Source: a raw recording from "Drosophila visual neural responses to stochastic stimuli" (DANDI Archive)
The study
The authors altered ion channel expression in single neuron types of the Drosophila motion-detection circuit, to ask how input timing relates to the speed tuning of direction-selective T4 (light edges) and T5 (dark edges) cells.

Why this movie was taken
It is one of many recordings, apparently a genetic control: its label suggests the slo overexpression transgene without a target cell type. A living female fly's optic lobe was imaged by two-photon microscopy (930 nm), with GCaMP6f in T4 and T5 neurons (brighter when calcium rises). Left: fluorescence, fixed contrast. Right: dF/F against each pixel's 25th percentile in this clip, -26.5% (black) to +381.9% (white), dim pixels damped. The session included sine-wave gratings, but what was shown during this clip, and when, is not stored. It covers raw frames 1-780 of 12762, four averaged per frame (about 0.31 s), 0 to 59.69 s, assuming 13 Hz (the series header says 3 Hz, taken as an error). Frames appear already motion-corrected, which can leave black margins and jumps; bleaching is uncorrected. Horizontal stripes or uniform flicker are probably stray stimulus light. Scale is not recorded; orientation may be rotated or mirrored. The clip was not chosen for its content.

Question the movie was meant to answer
Does T4/T5 calcium fluorescence change during the clip and, if so, where and when?

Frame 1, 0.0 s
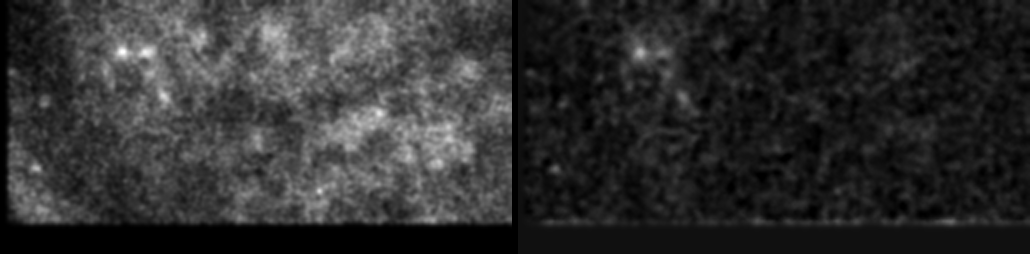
T4 and T5 cells compute the direction of visual motion: T4 dendrites in the medulla compare light-edge signals from neighbouring points in space, T5 dendrites in the lobula do so for dark edges, and both send axons to the lobula plate, where four layers each receive cells preferring one of four directions. The comparison depends on how fast and slow inputs are timed, which is why the study alters channels such as Slo, the calcium-activated potassium channel that helps repolarize neurons. Here the transgene apparently has no target cell type, so the circuit should respond roughly as in wild type.

At this moment most of the labelled neuropil is close to its resting calcium level. GCaMP6f gives a patchy baseline, as expected from densely packed T4/T5 processes, while dF/F stays low almost everywhere. The exception is a pair of neighbouring puncta and a third a short distance away, which sit modestly above their own baseline. They are probably axon terminals or swellings of a few cells with raised calcium, either responding locally or decaying from earlier activity. A faint, thin curved process nearby could be a neurite. The layers cannot be assigned from this frame, and whether a stimulus is on is unknown.

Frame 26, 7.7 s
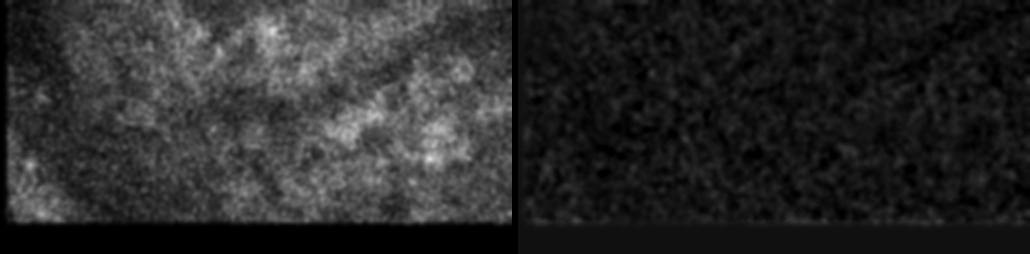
The few cells with raised calcium returned to baseline early in this interval, and the T4/T5 population then stayed quiet. The paired puncta and their neighbour were already gone at 1.2 s and did not reappear, while dF/F stayed near its floor through 7.7 s. A drop this quick fits the end of a brief calcium rise: pumps and exchangers clear calcium and GCaMP6f releases it within a fraction of a second to about a second. That favours the earlier idea of decaying activity. A small focus shift could also have removed such tiny structures, although the surrounding patchwork of bright neuropil largely held its pattern.

The steady patchwork therefore probably reflects where labelled processes are dense rather than where they are active. T4/T5 cells are known to respond weakly to static scenes or non-preferred motion, so this silence would fit a blank or stationary screen, but the stimulus is unknown.

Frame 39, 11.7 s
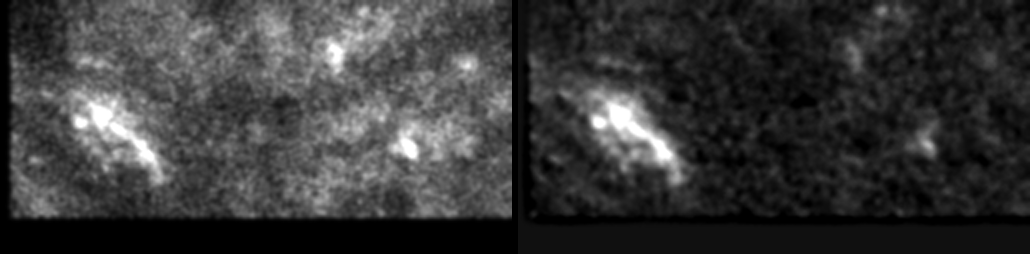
The T4/T5 population has left its quiet state. By 8.3 s fluorescence rises across nearly the whole field, most where baseline label is densest (by roughly 14% of baseline), as a weak calcium rise spread over many cells would produce, although a focus change could add to it. Label-poor tissue also brightens and is still brighter at 11.7 s; calcium explains that poorly, so it is probably stray light from a screen that has become brighter.

On this background, small groups of cells respond at different places and times. One group peaks near 8.9 s and fades, and two separate spots strengthen by 10.5-11.1 s. Then, at 11.4-11.7 s, an elongated cluster with a neighbouring punctum far exceeds all of these in dF/F, where only faint activity had flickered since about 9.5 s.

The abrupt rise probably reflects depolarization opening voltage-gated calcium channels in several adjacent processes or terminals. Neighbouring columns view neighbouring points in space, so staggered responses would fit edges crossing different receptive fields, although no clear sweep is visible yet. T4/T5 cells hardly respond to full-field flashes in other work (PMC13211874), so brightening alone would be a weak drive; a moving light edge, which favours T4, is a better candidate for the strong cluster. Stimulation near 8 s is therefore likely, but its pattern is unknown.

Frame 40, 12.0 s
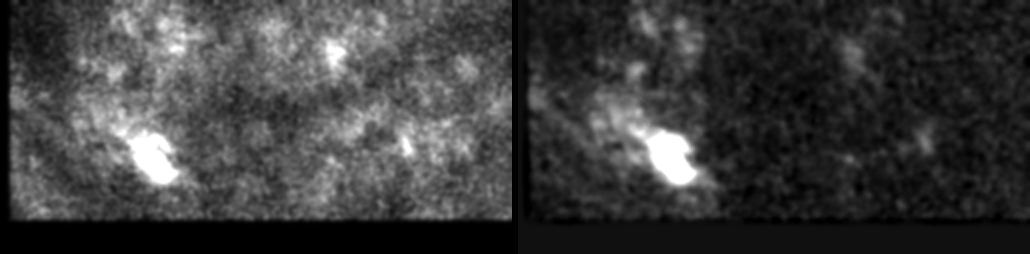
Calcium activity moves along the elongated cluster within about 0.3 s. The end with the neighbouring punctum falls from very strong to only modestly raised, while the opposite end swells into a broad patch at the display ceiling, so its true peak is unknown. Weak new patches also rise nearby, beyond the fading end, whereas the distant responding spots change little.

This handover weakens the earlier idea of a single active neurite: voltage spreads along a T4/T5 process within milliseconds, so staggered rise and fall more likely means that different cells or terminals are being activated in turn. Because neighbouring columns view neighbouring points, an edge crossing their receptive fields could produce it, but one step is not enough to establish a sweep. The fading end's rapid drop is near the limit of GCaMP6f decay, so a local tissue or focus shift may contribute, although the distant spots stay in place.

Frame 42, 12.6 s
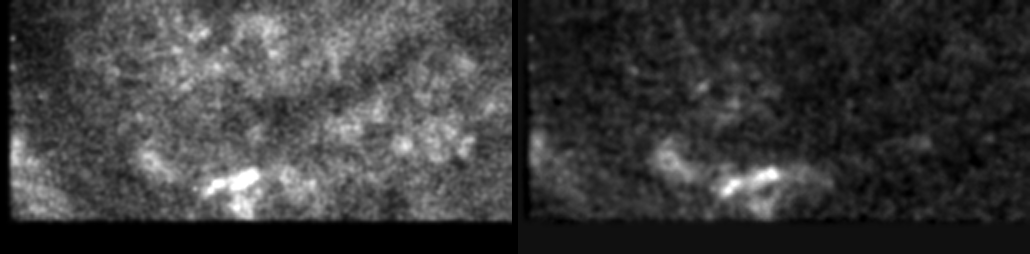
The wave of calcium activity keeps travelling, recruiting new T4/T5 processes in order along a curved path. By 12.3 s the saturated patch is shrinking while a separate punctum just ahead of it lights up, with a weaker extension beyond. By 12.6 s the old patch is only modestly raised, an elongated pair of segments leads with a branch beside it, and faint dF/F reaches farther on.

With the earlier handover, this makes several steps in one direction, which strengthens the idea of an edge crossing the receptive fields of neighbouring columns, each cell group depolarizing and then clearing its calcium. The curved path could be one lobula plate layer, whose cells share a preferred direction, but that is a guess. Spontaneous spread is not excluded; a grating should make the sweep recur.

A second group at the tissue margin rises modestly, while the distant spots fade. The surrounding baseline patchwork largely persists, which argues against a focus shift as the main cause.

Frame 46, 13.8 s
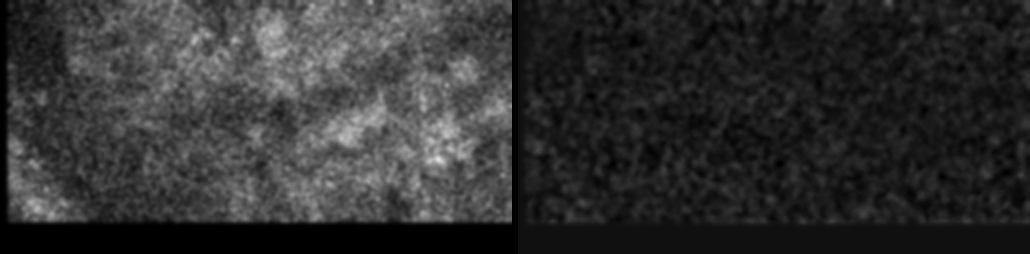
The T4/T5 groups stop being recruited and return to resting calcium, ending the bout of activity that began near 8 s. By 12.9 s the bright pair of segments has collapsed to a few weak puncta. The patch just ahead still carries calcium, but no new group beyond it becomes strong. The remaining activity, including the slower-fading group at the tissue margin, is barely visible at 13.2 s and gone by 13.5 s.

The brightness of label-poor tissue, which rose during the bout, does not fall back with the calcium. It probably comes from stray light, so the screen seems to have stayed bright while the cells fell silent. That favours a light edge that has finished crossing these receptive fields, or has stopped, over a stimulus that was switched off: T4/T5 cells signal change and motion, and a steady bright field gives them little drive. Calcium extrusion and GCaMP6f unbinding then set the fall.

The steepest drop coincides with a small tissue displacement, so a focus change may have exaggerated it. The larger baseline patches persist, however, and activity stays absent after the position recovers, so the return to rest is probably real.

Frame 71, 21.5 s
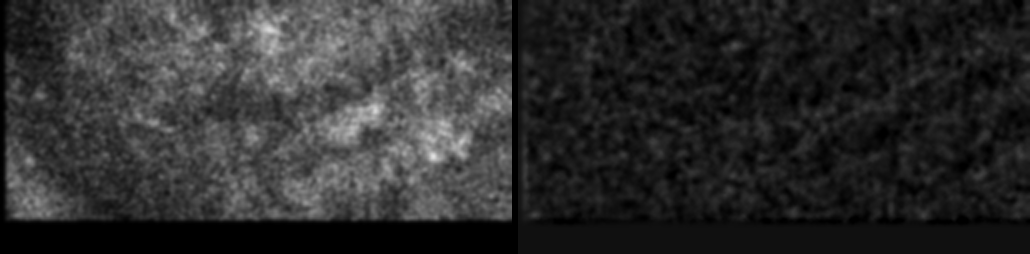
The T4/T5 population stays near rest for nearly eight seconds, apart from one weak local response. dF/F is close to its floor at almost every moment, and the large patches of baseline GCaMP6f persist. From 19.4 to 20.3 s a faint, elongated patch rises near where the earlier sweep began, on the side toward the tissue margin, then fades by about 21 s. It stays above noise for roughly a second, so it is probably a weak calcium rise in a few processes. A small tissue displacement at its start may add to it, but the patch remains after the tissue returns.

The tissue also shifts slightly around 16-18 s without producing any patch like those of the 8-13 s bout. This supports reading that bout as calcium activity rather than movement.

The brightness of label-poor tissue stays at its raised level until about 20 s, so the screen was probably still bright, and the silence is what a steady field should produce in motion-sensitive cells. The pause already slightly outlasts the roughly seven-second one before the bout. A single bout cannot establish a rhythm, and spontaneous activity remains possible.

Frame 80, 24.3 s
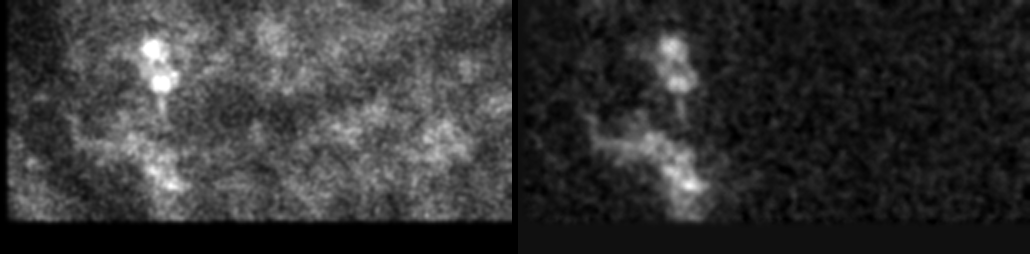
The T4/T5 population has left rest again, and calcium activity is spreading inward from the margin side. After quiet through 22.5 s, a faint patch near the margin at 22.8 s becomes a thin, weakly active process by 23.4 s. Recruitment then accelerates: a curved process is strongly active at 23.7 s, and by 24.0 s the branched patch beside it has joined, with a diffuse patch nearby. By 24.3 s the curved process has faded, the cluster's inner end is brightest, and two strong puncta with a thin stalk stand where the diffuse patch was.

The puncta and stalk are probably swellings or terminals on one neurite. The main sequence follows nearly the same path and direction as the first sweep, so it probably draws on cells with the same preferred direction and retinotopic order. Each group clears calcium as the next depolarizes, as an edge crossing neighbouring receptive fields would produce.

This time label-poor tissue has begun to dim since about 22 s, where it brightened around the first bout. If this is stray screen light, a dark edge is probably crossing, which would favour T5 cells over T4. Recordings from other flies in this series also become active at about this time, which favours stimulation over spontaneous activity, although the stimulus itself is not recorded.

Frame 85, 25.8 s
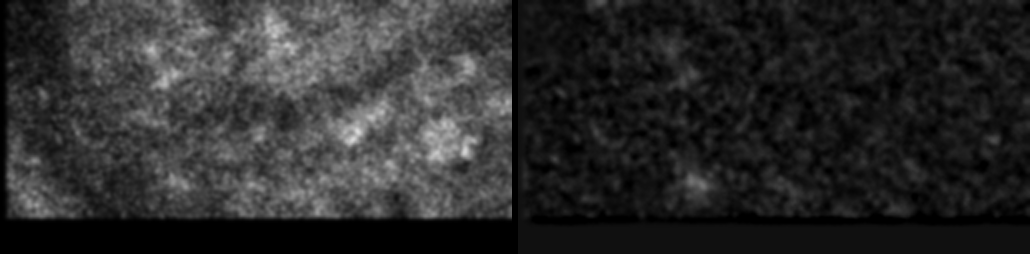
The wave of T4/T5 activity takes one more step inward, weaker than before, and then dies out. By 24.6 s the two puncta have dimmed sharply and their stalk is no longer visible, while the cluster's inner end stays active and new small puncta appear beyond it. At 24.9 s these have become a modest patch that outshines the fading cluster. That patch then weakens and is nearly gone by 25.5 s, with no strong response farther inward.

This extra handover carries the activity along the same inward path the first sweep took, supporting sequential recruitment of neighbouring cells. Meanwhile label-poor tissue dims to the level it had before 8 s. If that is stray light, the screen has gone dark again, so a dark edge driving T5 cells is the likeliest cause.

The ending is less orderly: the cluster's inner end and the original puncta keep weak signals after the newer patch fades, with only faint traces at 25.8 s. Calcium may clear more slowly there, or weak input may continue; a simple passing edge would not explain this order by itself. A slight tissue displacement accompanies the first drop and may exaggerate it, although the baseline patches persist.

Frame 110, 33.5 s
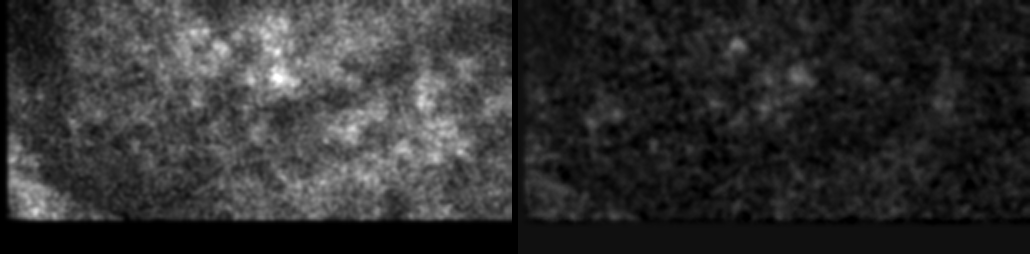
The T4/T5 population first completes its return to rest, then a weak rise spreads over much of it. The last raised puncta are gone by 27.1 s, and dF/F stays near its floor through 31.7 s, so calcium has been cleared and no strong drive follows. A faint compact patch appears at 32.0-32.3 s. Then, within about 0.6 s, fluorescence rises across the field, by roughly 15% of baseline where label is densest but at first hardly at all in label-poor tissue. That proportionality fits a weak calcium rise shared by many cells, or partly a small focus change, better than stray light.

By 33.5 s several small puncta well apart are modestly active, with a diffuse elongated patch on the far side, and the labelled band at the tissue margin is brighter too. The puncta are probably terminals or swellings of separate cells reached together by different parts of a pattern; the wide gaps do not show handover between neighbours.

This rise comes about 24.5 s after the similar one near 8 s, and both precede any strong local sweep. It suggests that a stimulus step is being repeated, although T4/T5 cells hardly respond to full-field flashes in other work (PMC13211874), so such a step would explain only a weak response.

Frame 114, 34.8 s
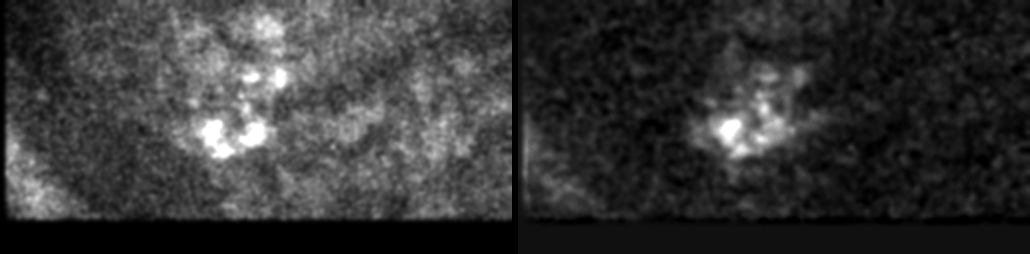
The third bout turns from weak, scattered activity into a strong local response. The earlier puncta fade through 33.8 s, and by 34.2 s dF/F is close to rest, with one patch faintly raised. Then, within about 0.3 s, a compact cluster in previously quiet neuropil raises its calcium strongly, with weaker patches nearby. By 34.8 s an adjacent patch, on the side toward the dim margin, has become the strongest, reaching the display ceiling, while the first cluster stays active and resolves into several puncta, probably terminals or swellings of different cells. The separate labelled band at the tissue margin also rises.

This could be widening recruitment or the start of a handover: an edge reaching neighbouring receptive fields could cause it, with the first cells still driven or still clearing calcium, but two frames cannot establish a sweep. Label-poor tissue is brightening as it did during the first bout, so if that is stray light a light edge is entering, which favours T4 cells. A slight tissue shift may sharpen some puncta, but baseline patches elsewhere persist, so focus alone is an unlikely cause.

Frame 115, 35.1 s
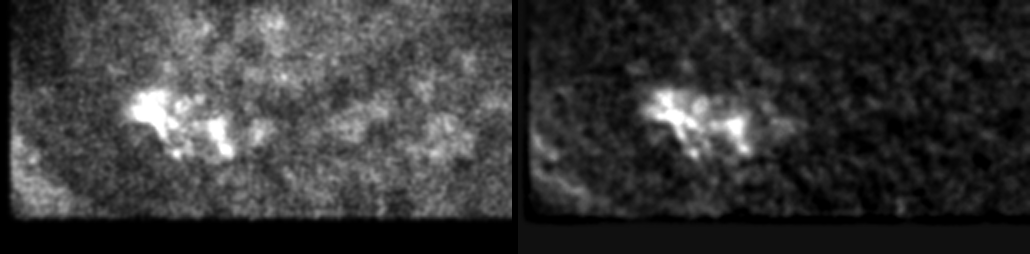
T4/T5 activity moves on to a new group of processes, continuing in the direction it took from the first cluster to the adjacent patch: toward the dim margin, opposite to the first two sweeps. Within about 0.3 s, neuropil that was near baseline fills with a strongly active, branched patch at the display ceiling. The patch that led at 34.8 s stays bright, with a punctum at its end, while the first cluster falls to a weak remnant and its outlying puncta disappear.

Three groups now peak in sequence, which fits an edge crossing neighbouring receptive fields better than simple widening. The path runs beside that of the earlier sweeps with limited overlap. Since T4/T5 axons end in four adjacent lobula plate layers, each with one preferred direction (PMC5582866), the two paths may lie in different layers that prefer opposite motion, though layers cannot be confirmed here.

The radiating branches rise together, so they may belong to one arbor, such as an axon terminal, although several intermingled cells could look the same. A tissue shift accompanies this step but is much smaller than the distance between groups, and baseline patches elsewhere persist.

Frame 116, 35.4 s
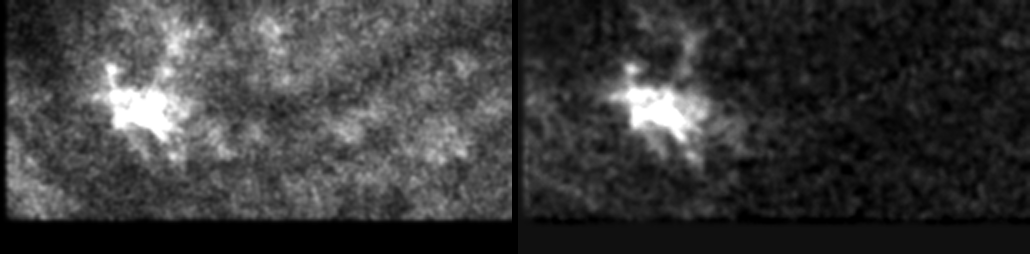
The T4/T5 wave takes another step in the same direction, now driving a larger group of processes. The branched patch stays at the display ceiling and broadens on its leading side, filling in between its branches and gaining a punctum and a short extension ahead. The patch behind it, bright one frame ago, falls to a faint haze.

Loss at the rear with gain at the front again fits an edge leaving some receptive fields while entering their neighbours. The uneven widening makes a single arbor less likely than I suggested: several intermingled cells are probably active, although saturation hides their boundaries and true peak.

A weakly active strand also appears to one side, perhaps a neurite joining this group or separate cells beginning to respond. The tissue shifts slightly along the wave's direction and may exaggerate the rear's steep fall, but the front advances farther than that and baseline patches elsewhere persist.

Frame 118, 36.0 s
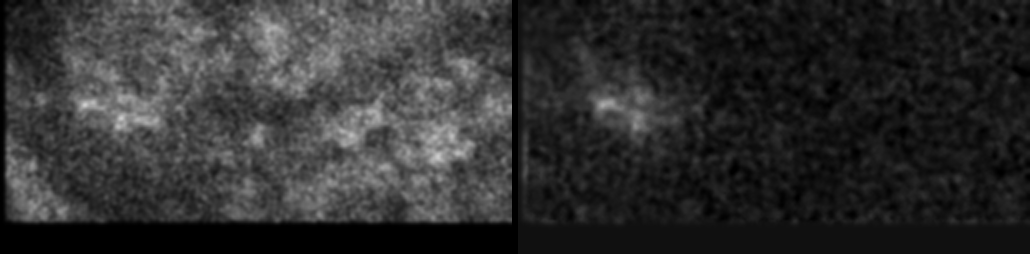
The T4/T5 wave makes one last step toward the dim margin and then fades over about 0.6 s. By 35.7 s the trailing part of the large group has lost much of its calcium and the side strand is nearly gone, but two foci remain strong: the short extension ahead has become a bright punctum still gaining calcium, and a second compact spot behind it is close to the display ceiling. A thin process farther forward is weakly active. By 36.0 s both foci are still clearly raised, at roughly 150-200% dF/F, and no strong group follows.

The front peaking after the rear fits an edge moving on. Both foci then decline together, so drive probably ended or the edge left the receptive fields sampled here, leaving calcium extrusion and GCaMP6f unbinding to set the fall. The brightness of label-poor tissue has by now risen and levelled off as it did in the first bout, which again suggests a screen left bright behind a light edge.

The three strong sweeps each lasted about 1-1.5 s and began roughly 12 and 11 s apart. Evenly timed edges crossing in opposite directions would reach the same neuropil after different delays, so this spacing makes repeated stimulation plausible, though unproven.

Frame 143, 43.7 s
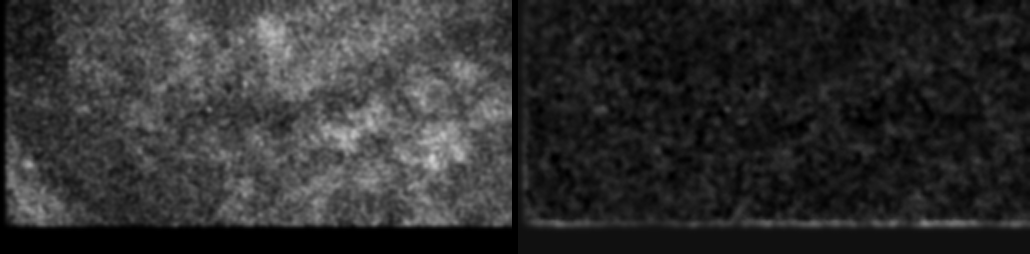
The T4/T5 population finishes its third bout and settles back to rest. The two foci have cleared most of their calcium by 36.3 s. After a pause of about half a second, a broken string of weak patches rises at 36.9 s, farther toward the tissue margin, still shows at 37.2 s and is gone by 37.5 s. It is a separate, brief rise, not calcium left over from the sweep. Its cells lie beyond the sweep's last position, so they may be the next ones an edge reached, weakly driven, or may respond to something else. A small tissue shift at 36.9 s may contribute, but the string outlasts it.

From 37.5 to 43.7 s dF/F stays near its floor. The large baseline patches persist throughout, so the tissue is still in view and the silence is probably real; the thin bright line at the image border comes from motion correction. Label-poor tissue stays at its raised brightness, so if that is stray light the screen is still bright, and motion-sensitive cells would have little to respond to.

If the strong sweeps follow a schedule of roughly 11-12 s, another should begin near 45-46 s, which would test the idea of repeated stimulation.

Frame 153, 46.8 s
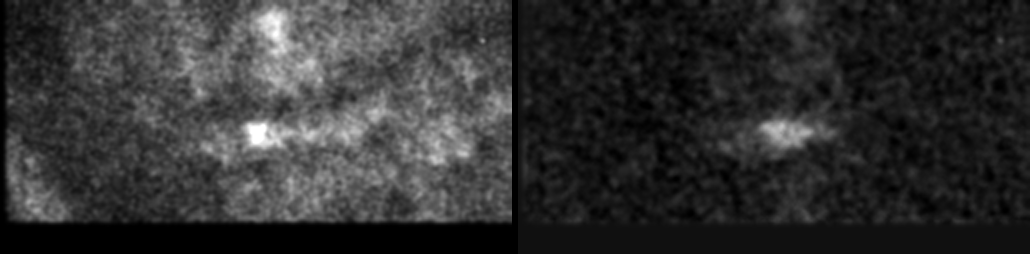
The T4/T5 population stays at rest through 46.2 s and then starts a fourth bout: by 46.8 s one compact group has strongly raised its calcium, with weaker activity extending along the neighbouring process or cells on both sides. Across a strip of dimmer neuropil, a second group brightens too, but its dF/F is modest because its baseline GCaMP6f signal was already high. These are probably different cells depolarizing at about the same time, perhaps in separate layers, although layers cannot be identified here.

Onset within about 0.6 s, roughly 12 s after the third strong sweep began, comes close to the predicted 45-46 s. Recordings from other flies of this series also become active at about this time after their start, so a shared stimulus schedule is now more likely than rhythmic spontaneous activity. Label-poor tissue has just begun to dim, as it did around the second bout, which hints at a dark edge and T5 cells. No handover is visible yet, so the direction of motion cannot be inferred.

A small tissue shift accompanies the onset, and some baseline patches look weaker, so focus may contribute to the faint changes, but it is unlikely to create the strong compact response.

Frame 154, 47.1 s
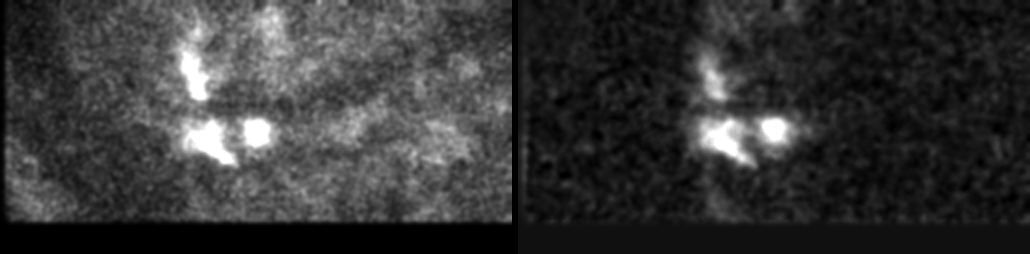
The fourth T4/T5 bout strengthens and moves sideways, with handover now visible on both sides of the dim strip. The first group keeps a compact core, now at the display ceiling, while its extension on the far side fades. On the other side, where calcium was only faintly raised at 46.8 s, a branched patch also reaches the ceiling. Across the strip, the earlier group fades as an elongated group appears in line with this patch.

Both populations thus shift the same way within about 0.3 s, as expected if they share a retinotopic map and an edge reaches neighbouring receptive fields; one step cannot prove a sweep. Opposing lobula plate layers should not both prefer this motion, so the bands may instead be other layers or neuropils. They could also be parts of the same cells, making my separate-cells reading too firm, although no bridge is visible. The core's persistence suggests continuing drive or slow clearance. Some baseline patches weaken, but focus alone would hardly produce these aligned, strong rises.

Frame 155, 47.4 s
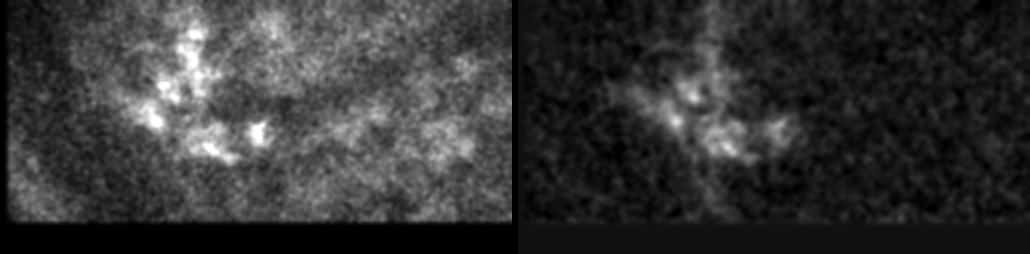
The fourth T4/T5 wave takes another step in the same direction, toward the dim margin as in the third sweep, but now spreads over more sites at lower calcium. Within about 0.3 s, the compact core and the branched patch both fall from the display ceiling to roughly 220-250% dF/F, and the elongated group across the strip fades too. Ahead of them, two separate puncta become the brightest new sites, one with a diffuse tail reaching farther on, in neuropil that was only weakly raised at 47.1 s.

Three groups rising in turn support an edge crossing neighbouring receptive fields. The core's quick fall shows that its persistence was brief, consistent with a loss of drive followed by calcium clearance. The wave uses much the same strip of neuropil as the third sweep, so both probably involve cells with one preferred direction. Weak signal also links the two bands near their leading end, so my reading of them as distinct layers is less secure: they may converge there, or belong partly to the same cells. Slight tissue movement may exaggerate the falls, but distant baseline patches persist and new sites have lit up, so focus alone is unlikely.

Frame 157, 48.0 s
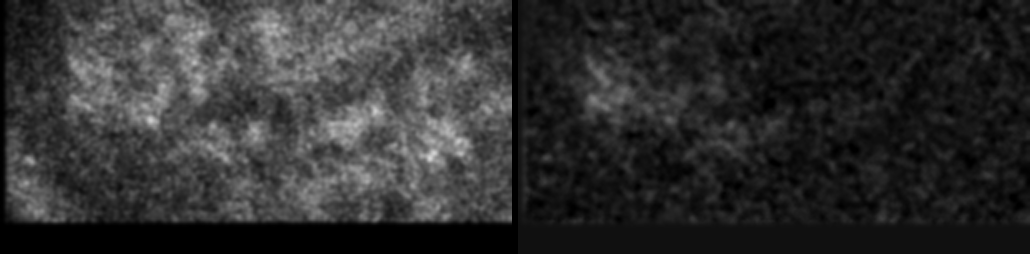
The fourth T4/T5 wave recruits one more set of processes toward the dim tissue margin, then fades. By 47.7 s a broad, mottled patch of modest dF/F fills the neuropil where only a diffuse tail had reached. One of the two leading puncta persists at its trailing corner, while the other has dimmed and the branched patch and core have lost most of their calcium. By 48.0 s only a weak haze remains, strongest at the forward edge beside the label-poor margin.

The last signal sits farthest along the path, which again fits an edge crossing neighbouring receptive fields. The wave may end because few labelled processes lie beyond, or because drive stopped. The patch lies ahead of both bands, supporting convergence there, though intermingled cells would look the same. Distant baseline patches persist, so a focus change alone is unlikely to explain the fall. This bout lasts about 1.5 s, much like the earlier strong sweeps, which modestly supports repeated stimulation.

